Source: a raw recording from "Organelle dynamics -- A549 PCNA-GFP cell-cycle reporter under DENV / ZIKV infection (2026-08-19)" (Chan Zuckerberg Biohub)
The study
A549 human lung adenocarcinoma cells, endogenously tagged with PCNA-GFP, were left uninfected (well B2) or infected at MOI 5 with Dengue (B3) or Zika virus (B4), 25 fields per condition. They were seeded at 70,000 cells per well and imaged in 3D on the mantis label-free and light-sheet microscope. The collection pairs label-free and fluorescence images to follow organelle and cell-cycle dynamics under infection.

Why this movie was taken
It is one Dengue field of many, not chosen for what it shows, and may be uneventful. Left: PCNA-GFP (white), a reporter of S-phase DNA replication foci. Right: label-free phase of the same field, one plane. 67 frames, 30 min apart, 5 to 38 h after infection; 0.227 µm per pixel. Infection preceded filming. Limits: no channel reports which cells are infected; the fluorescence projection may miss part of the cells' depth, is reduced in size and shown at gamma 0.55 with fixed contrast, so bright parts can saturate; bleaching, drift and focus are uncorrected. Fields of one well may overlap and are not independent replicates. Virtual-stain channels are not shown.

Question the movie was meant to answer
How, if at all, do PCNA signal, cell-cycle behaviour and cell appearance change over time in a Dengue-exposed culture, compared with uninfected and Zika fields?

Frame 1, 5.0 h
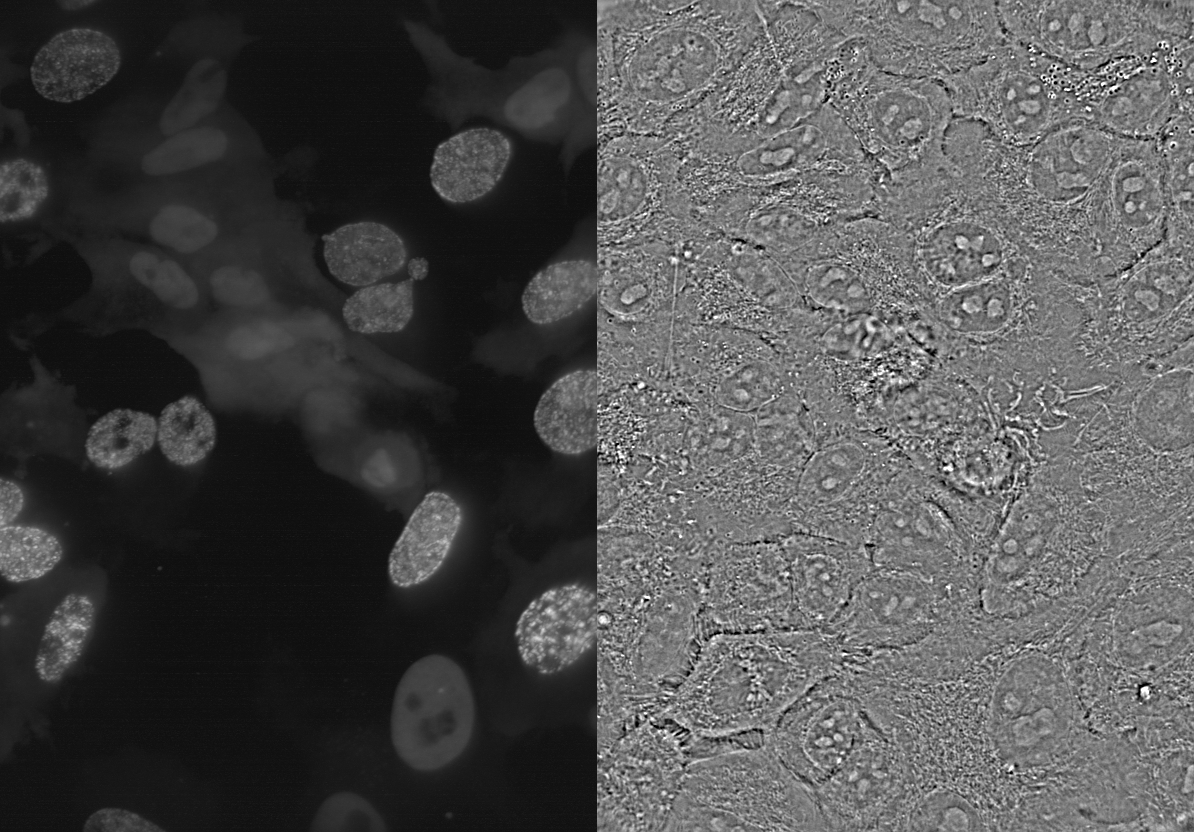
This is a nearly confluent layer of A549 lung carcinoma cells, many carrying GFP on their own PCNA, the sliding clamp that holds DNA polymerase on the template. Many other nuclei that are plain in phase give no detectable signal, so the reporter samples only part of the culture. PCNA is diffuse in the nucleus outside S phase and gathers at replication sites during it, so the foci mark cells copying DNA. Dengue is an RNA virus known to replicate on ER membranes in the cytoplasm, so any effect on the nuclear cycle would be indirect, through stress, interferon or damage signalling. The experiment asks whether such effects appear.

At 5 h the culture is asynchronous. Many nuclei are in S phase: some carry fine, dispersed foci, as in early S, while one near the right edge has coarser clusters, suggesting a later stage. The large, smooth nucleus with dark nucleoli is not replicating; it could be in G2, but size alone cannot show this, because equally large, smooth nuclei in uninfected fields stay unchanged for the whole recording, as a resting polyploid cell would. A central group has weak nuclear PCNA and a cytoplasmic haze, consistent with G1 or quiescence. A small PCNA-positive body beside two closely apposed nuclei looks like a micronucleus, perhaps from an earlier faulty division. In phase, most cells are spread with clear nucleoli, but a few central ones are rough and granular, possibly dying. None of this can yet be attributed to Dengue.

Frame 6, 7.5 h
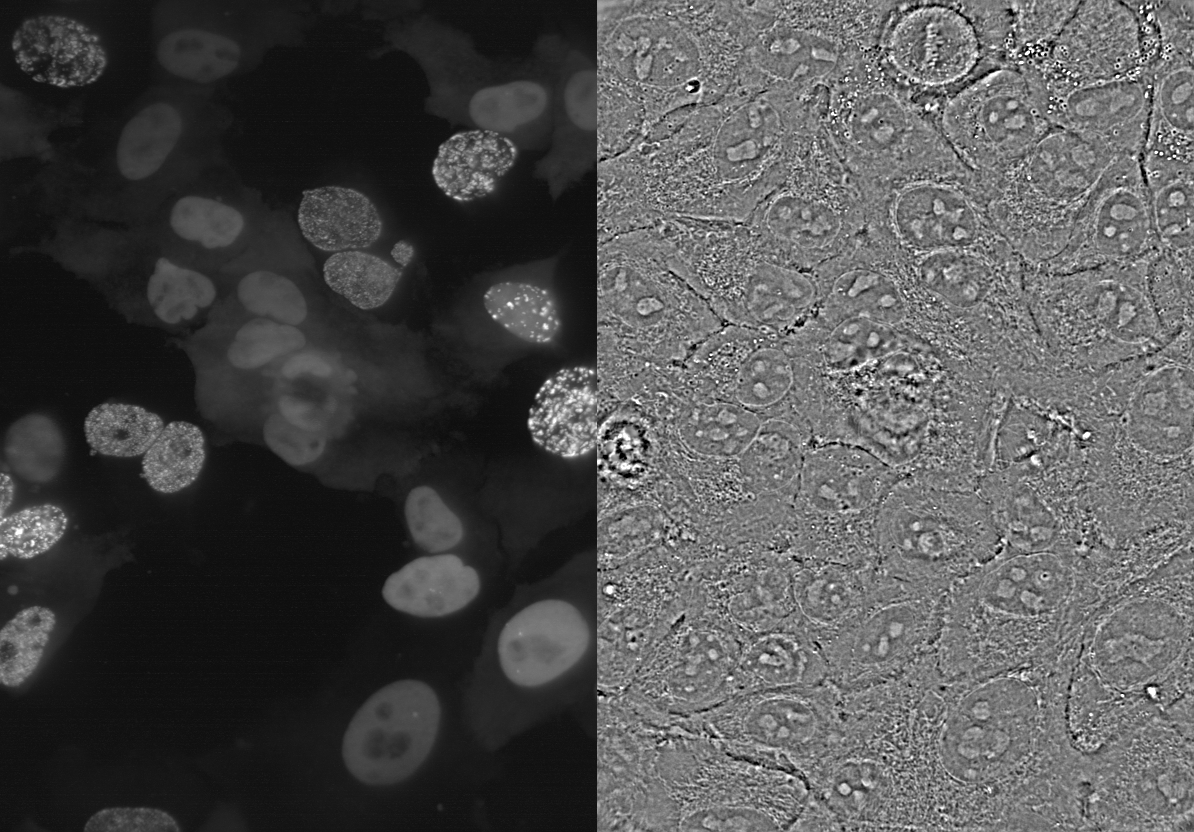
Several cells are moving through the last stages of S phase in the usual order. The elongated nucleus below the central group went from fine foci to fewer, larger clusters by 7.0 h, then to smooth PCNA by 7.5 h. That order fits late-replicating heterochromatin being copied last, then PCNA being unloaded as the cell enters G2. The coarse-focus nucleus nearby had largely finished by 6.0 h, and the one to the right of the close pair now keeps only a few large late-S foci. The pair and its micronucleus stay finely speckled, so the micronucleus can still import and probably load PCNA.

At the top, a cell has rounded into metaphase with a visible chromosome plate but no detectable PCNA-GFP, so untagged cells are cycling too. One granular central cell has flattened and shows an ordinary nucleus, so it was not dying; its neighbour remains granular. A left-edge cell blebbed violently, then shrank, possibly dying. No Dengue-linked arrest is evident.

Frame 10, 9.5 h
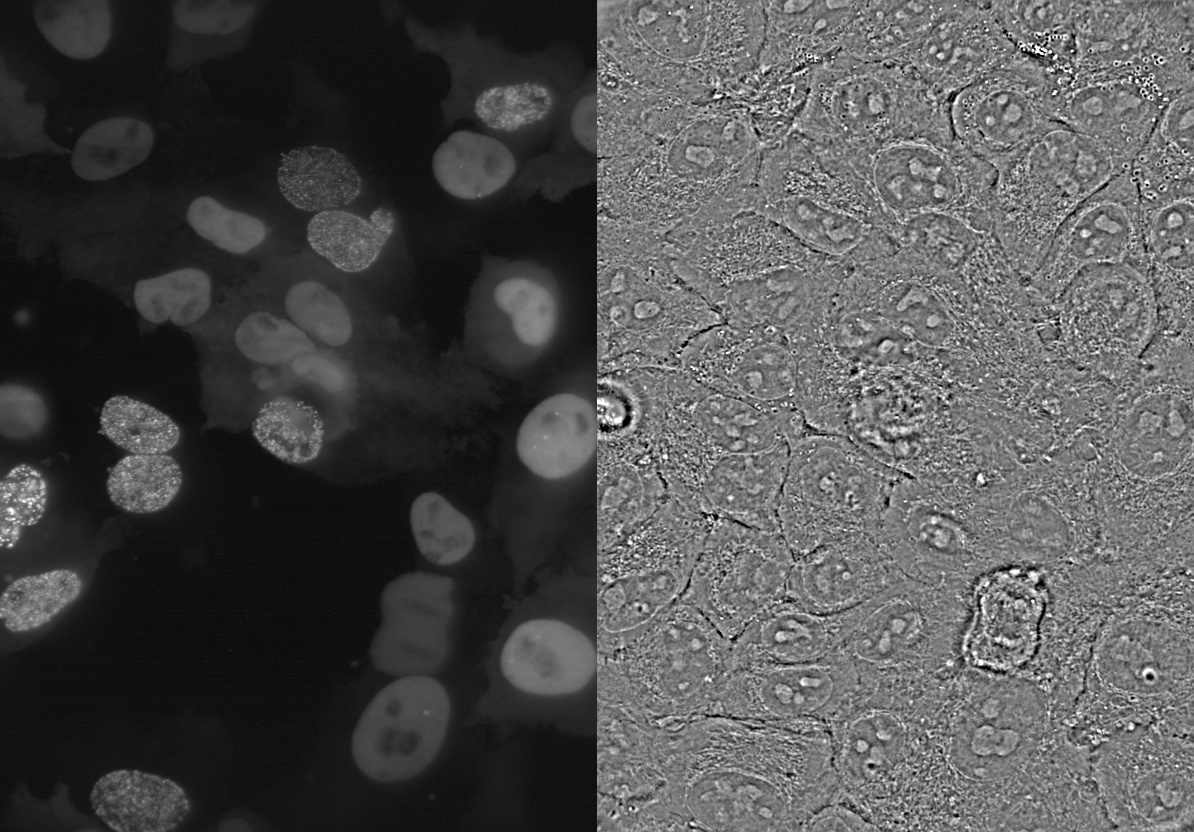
The cycle is turning over at all three major transitions. Two nuclei start replicating: the lowest of the central group goes from smooth PCNA at 7.5 h to sparse foci at 8.0 h and dense foci by 8.5 h, and one at upper right gains foci by 8.5 h. PCNA is probably loading as origins fire, so the central nucleus was in G1, not quiescent. Meanwhile four late-S nuclei lose their foci, one by 8.0 h, two largely by 8.5 h and one by 9.5 h, as finished clamps are presumably unloaded.

Below them, a cell with smooth, G2-like PCNA goes from an intact nucleus at 9.0 h to late anaphase at 9.5 h. Its envelope has broken down, so PCNA fills the pinching cell and is dimmer over the two chromosome sets. Mitosis this fast argues against a spindle-checkpoint delay. The PCNA-negative metaphase cell is no longer rounded from 8.0 h, consistent with division. These cells show no obvious block, but their infection status is unknown.

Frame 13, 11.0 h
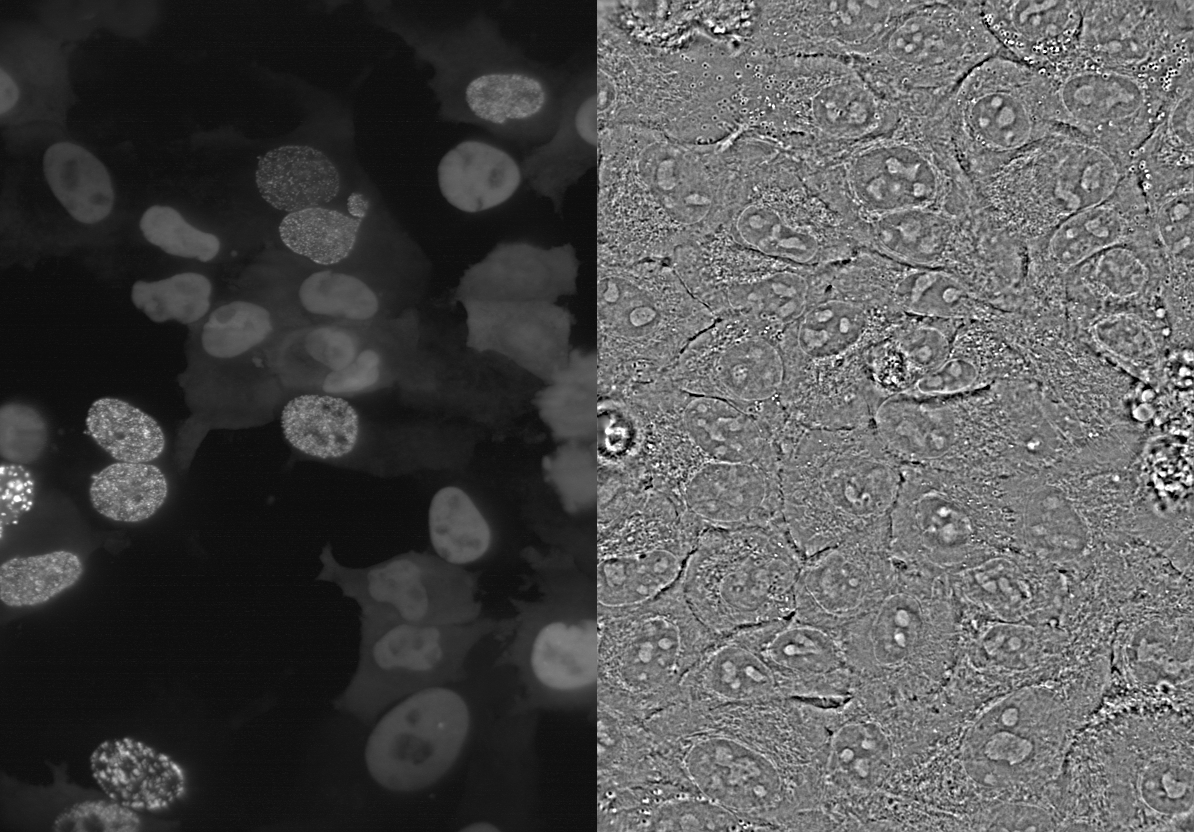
Two more PCNA-positive cells complete the G2-to-mitosis step, each quickly. The right-hand cell with a bent nucleus at 9.5 h rounds up by 10.0 h with PCNA spread through the whole cell, as expected once the envelope opens. It is split into two blebbing daughters by 10.5 h, which flatten by 11.0 h. Its right-edge neighbour still has an intact nucleus at 10.0 h, rounds up by 10.5 h and is dividing by 11.0 h. The earlier anaphase pair re-forms nuclei from 10.0 h and gradually reimports PCNA, without foci, so they are in early G1.

S phase also advances: the bottom-left nucleus goes from fine foci to large clusters, consistent with late replication. The micronucleus now stands further from its nucleus, still speckled.

At the centre, two smooth nuclei bend around a PCNA-poor hollow at 10.5 h, as the granular body shrinks. Probably a dying cell is being engulfed or is pressing on neighbours; a vacuole is possible. No general arrest is visible.

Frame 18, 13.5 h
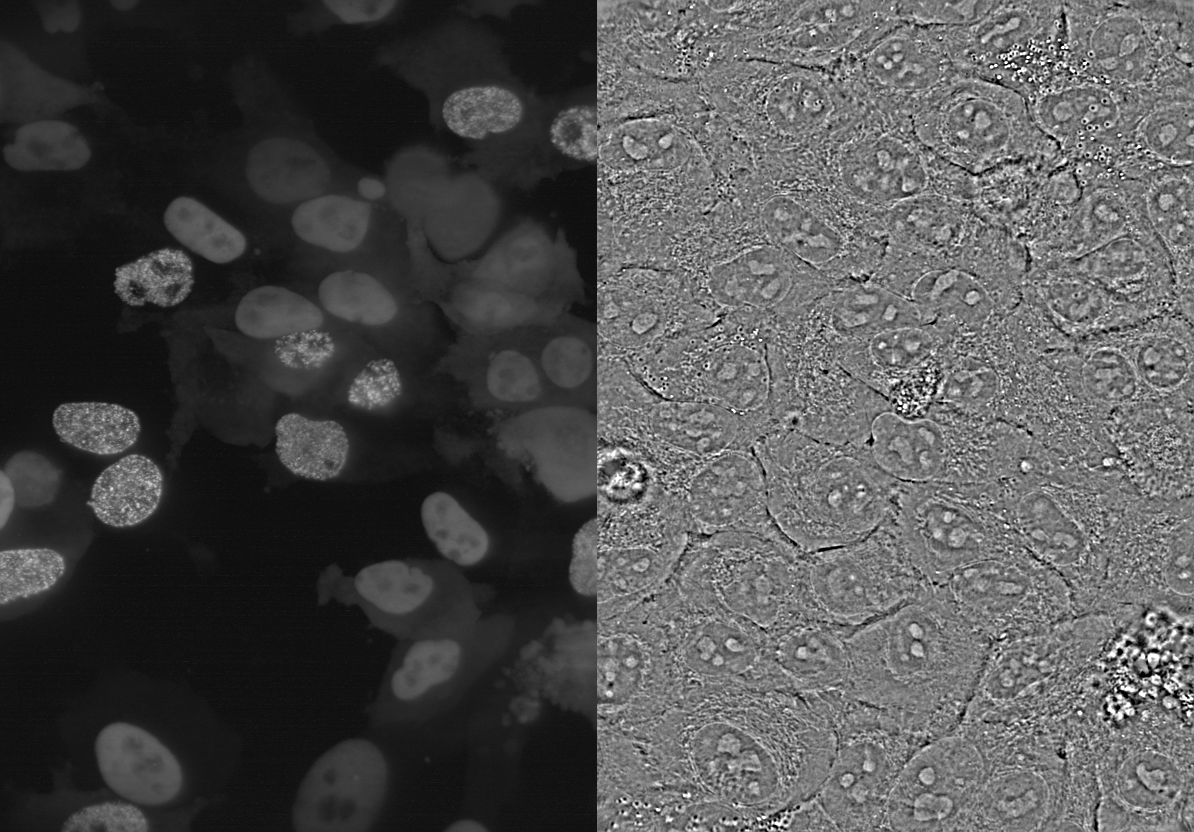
Traffic through both ends of S phase stays brisk. The nucleus left of the central group fires by 12.0 h, then the two bent central nuclei follow, one faintly by 12.5 h and its neighbour by 13.5 h; near-synchrony could mean they are sisters. Whatever the granular body beside them is, their deformation did not prevent replication. The bottom-left nucleus loses its late-S clusters by 12.0 h, entering G2.

The close pair and its micronucleus all turn smooth between about 12.0 and 12.5 h. Such coordinated unloading suggests a shared cytoplasm, perhaps one binucleate cell. No coarse late stage was seen, so complete replication is unproven.

The large upper-right nucleus crumples at 12.0 h, releases PCNA through a rounded cell at 12.5 h and has become two daughters by 13.0 h. The lower-right cell is different: it rounds up by 11.5 h, looks two-lobed at 12.0 h, then remains blebbed and granular through 13.5 h. This may be death during or after division, or slow respreading; one such cell does not implicate Dengue.

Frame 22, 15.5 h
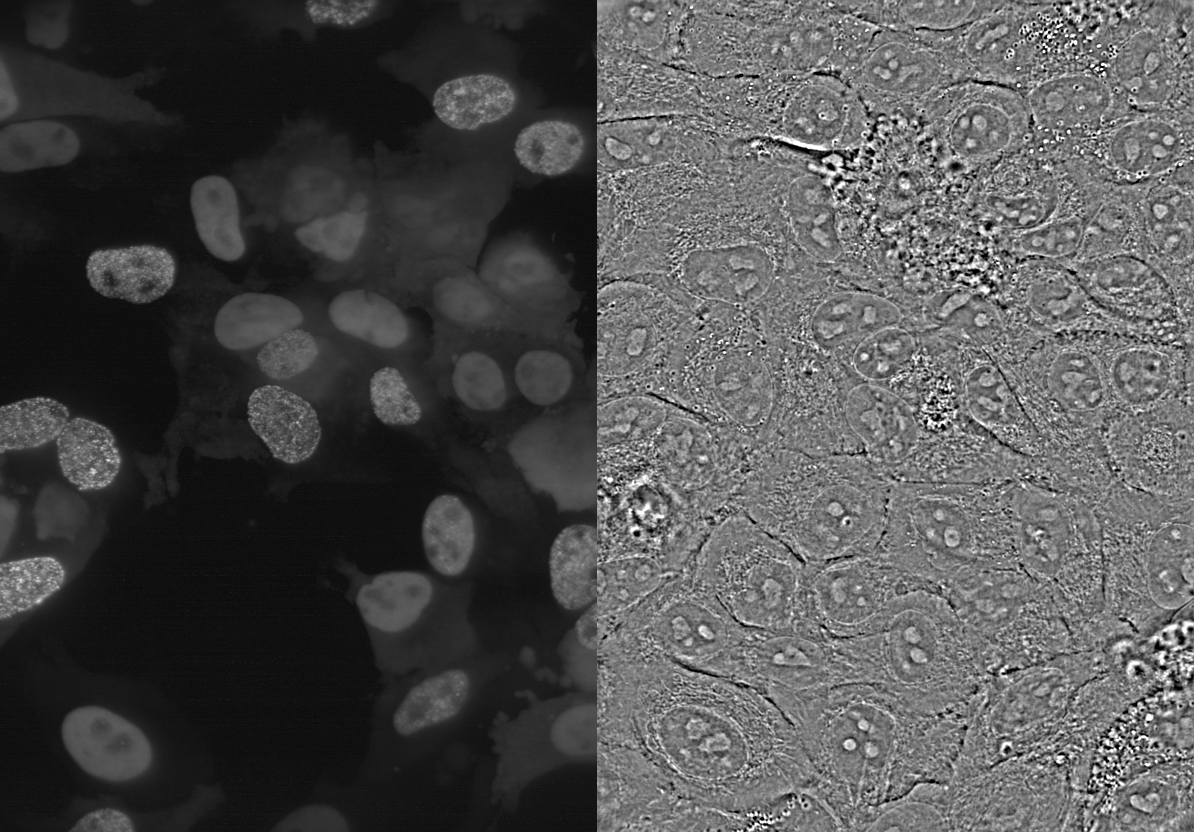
Replication spreads from its starting sites in the central cells. The two small nuclei there turn from bright, coarse PCNA clusters into finer, more even speckle, and the nucleus to their upper left does so more mildly. Early clusters probably give way as neighbouring origins fire, so coarse foci alone do not mean late S. The indented central nucleus keeps its foci while rounding into an oval, showing its deformation was reversible. More cells enter S phase: the top-edge nucleus gains foci by about 15.0 h and one in the lower right by 15.5 h.

The upper-right daughters flatten by 14.5 h, their PCNA still largely diffuse. One half of the lower-right cell also spreads and forms a smooth nucleus by 15.5 h, as a daughter slow to respread would, while the other half stays a granular mass.

At 15.5 h the cell holding the former close pair changes abruptly. Its cytoplasm, ordinary at 15.0 h, turns granular throughout, one nucleus blurs and the other becomes angular. The two nuclei failing together in one granular territory supports a shared cytoplasm, so this is probably a single binucleate cell starting to die. It left S phase about three hours earlier. Dengue cannot be assigned as the cause.

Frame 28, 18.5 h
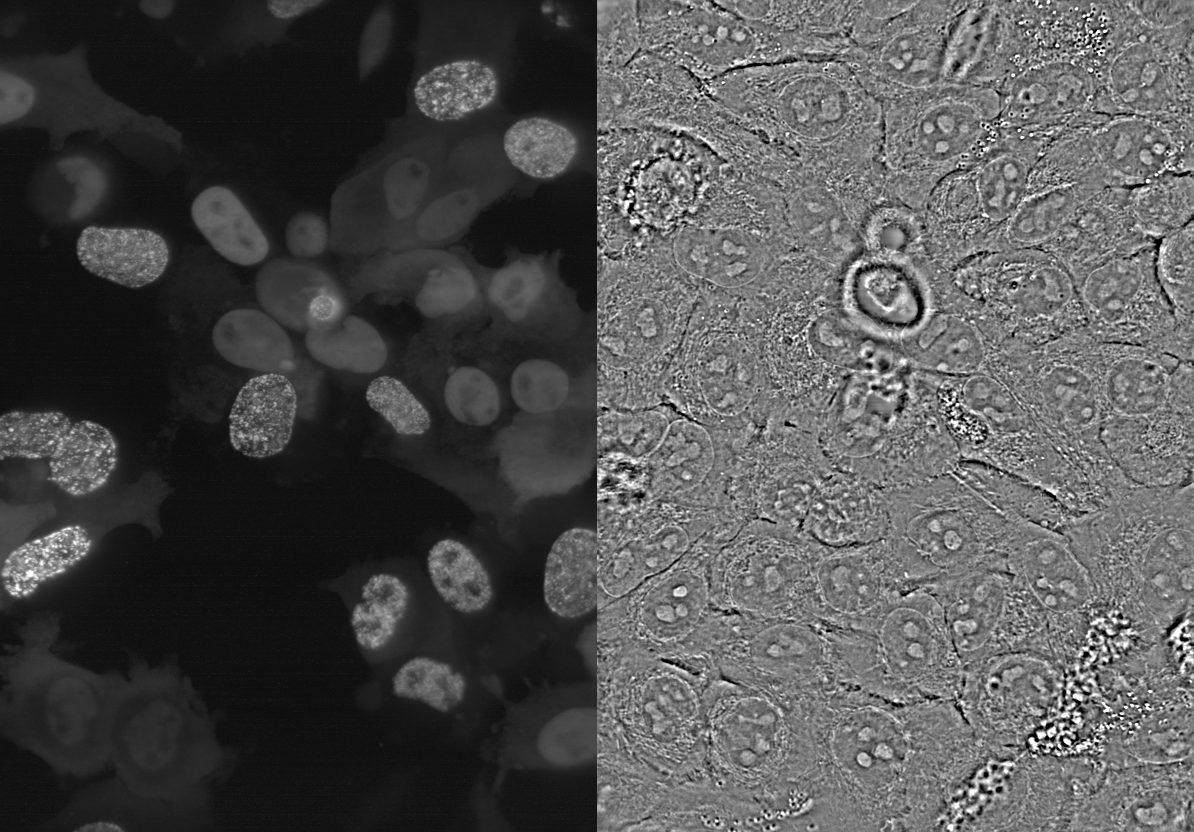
Death now runs alongside proliferation. The former close pair collapses into one compact mass inside its shrinking, granular cell at 16.0 h, with PCNA leaking into the cytoplasm, and the cell breaks into blebs by 16.5 h. By 18.0 h smooth, refractile bodies and a small PCNA-bright ring remain, perhaps condensed nuclear fragments. The small S-phase nucleus below follows, blurring by 17.0 h and shrinking to a remnant by 18.5 h. Apoptosis is likely; Dengue, replication stress or a neighbour effect are all possible. At upper left, a cell rounds abruptly with PCNA pushed into a crescent at 18.5 h, perhaps another early death.

Elsewhere the cycle continues. The lower-left G2 cell rounds up at 16.5 h with a chromosome plate and is two daughters by 17.0 h, and a cell without detectable tag probably also divides around 17.0–17.5 h. Two lower-right nuclei acquire clear replication foci, by 16.0 h and about 17.5 h.

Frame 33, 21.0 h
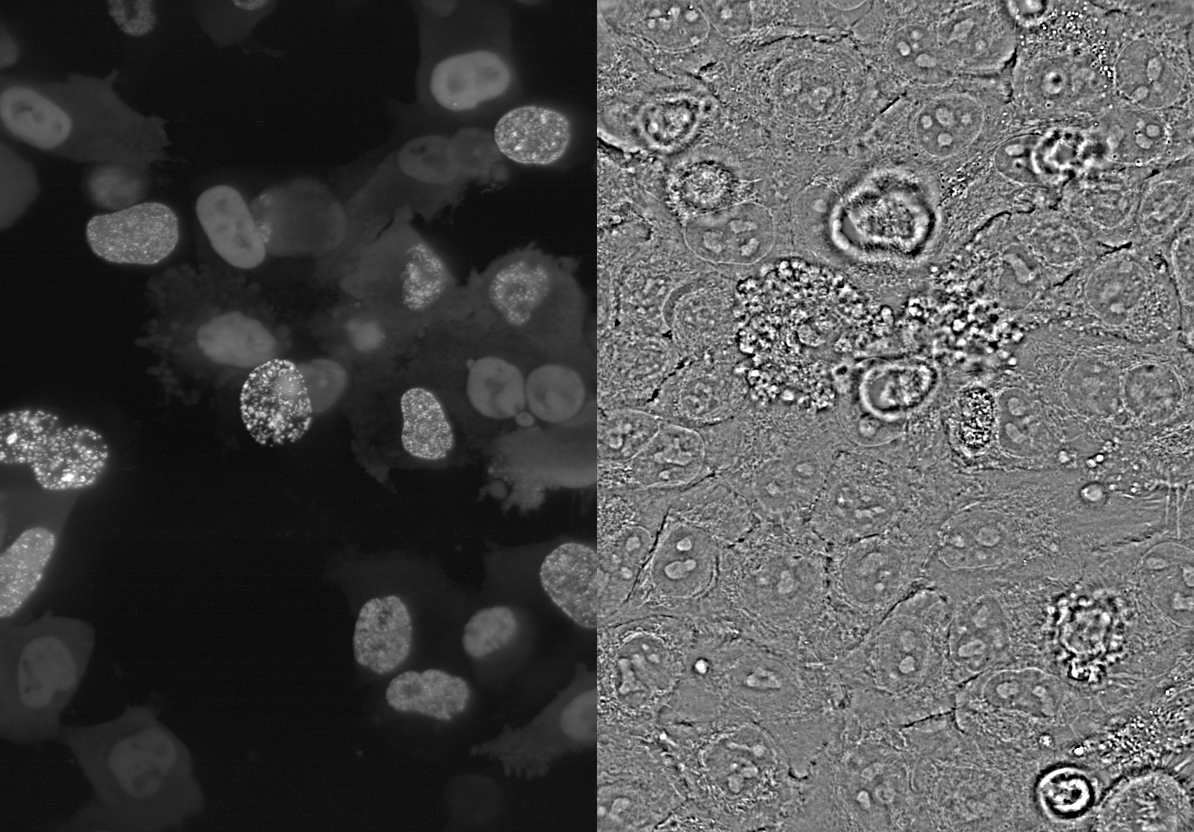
Death spreads through the centre while neighbouring cells keep replicating. The right of two smooth central nuclei collapses by 20.5 h and is a small remnant by 21.0 h, when the left one shrinks inside a violently blebbing cell. Apoptosis is likely, and the absence of foci in both means active replication was not required. A lower-right nucleus, intact and still carrying foci at 20.5 h, is contracted in a blebbing cell at 21.0 h. The earlier refractile corpse swells and its PCNA-bright ring disperses, perhaps secondary necrosis. The clustering could reflect local viral spread, shared stress or chance.

Meanwhile the upper-right nucleus goes from fine foci to large clusters by 20.0 h, then nearly smooth PCNA by 20.5 h. It first showed foci at 8.5 h, so its S phase took about 12 h. The nucleus below the dying pair and the paired left-edge nuclei also coarsen towards late S. Two nuclei right of centre gain foci by 20.5–21.0 h, and an untagged left-side cell probably divides around 20.0–20.5 h. Whatever is killing cells imposes no culture-wide arrest.

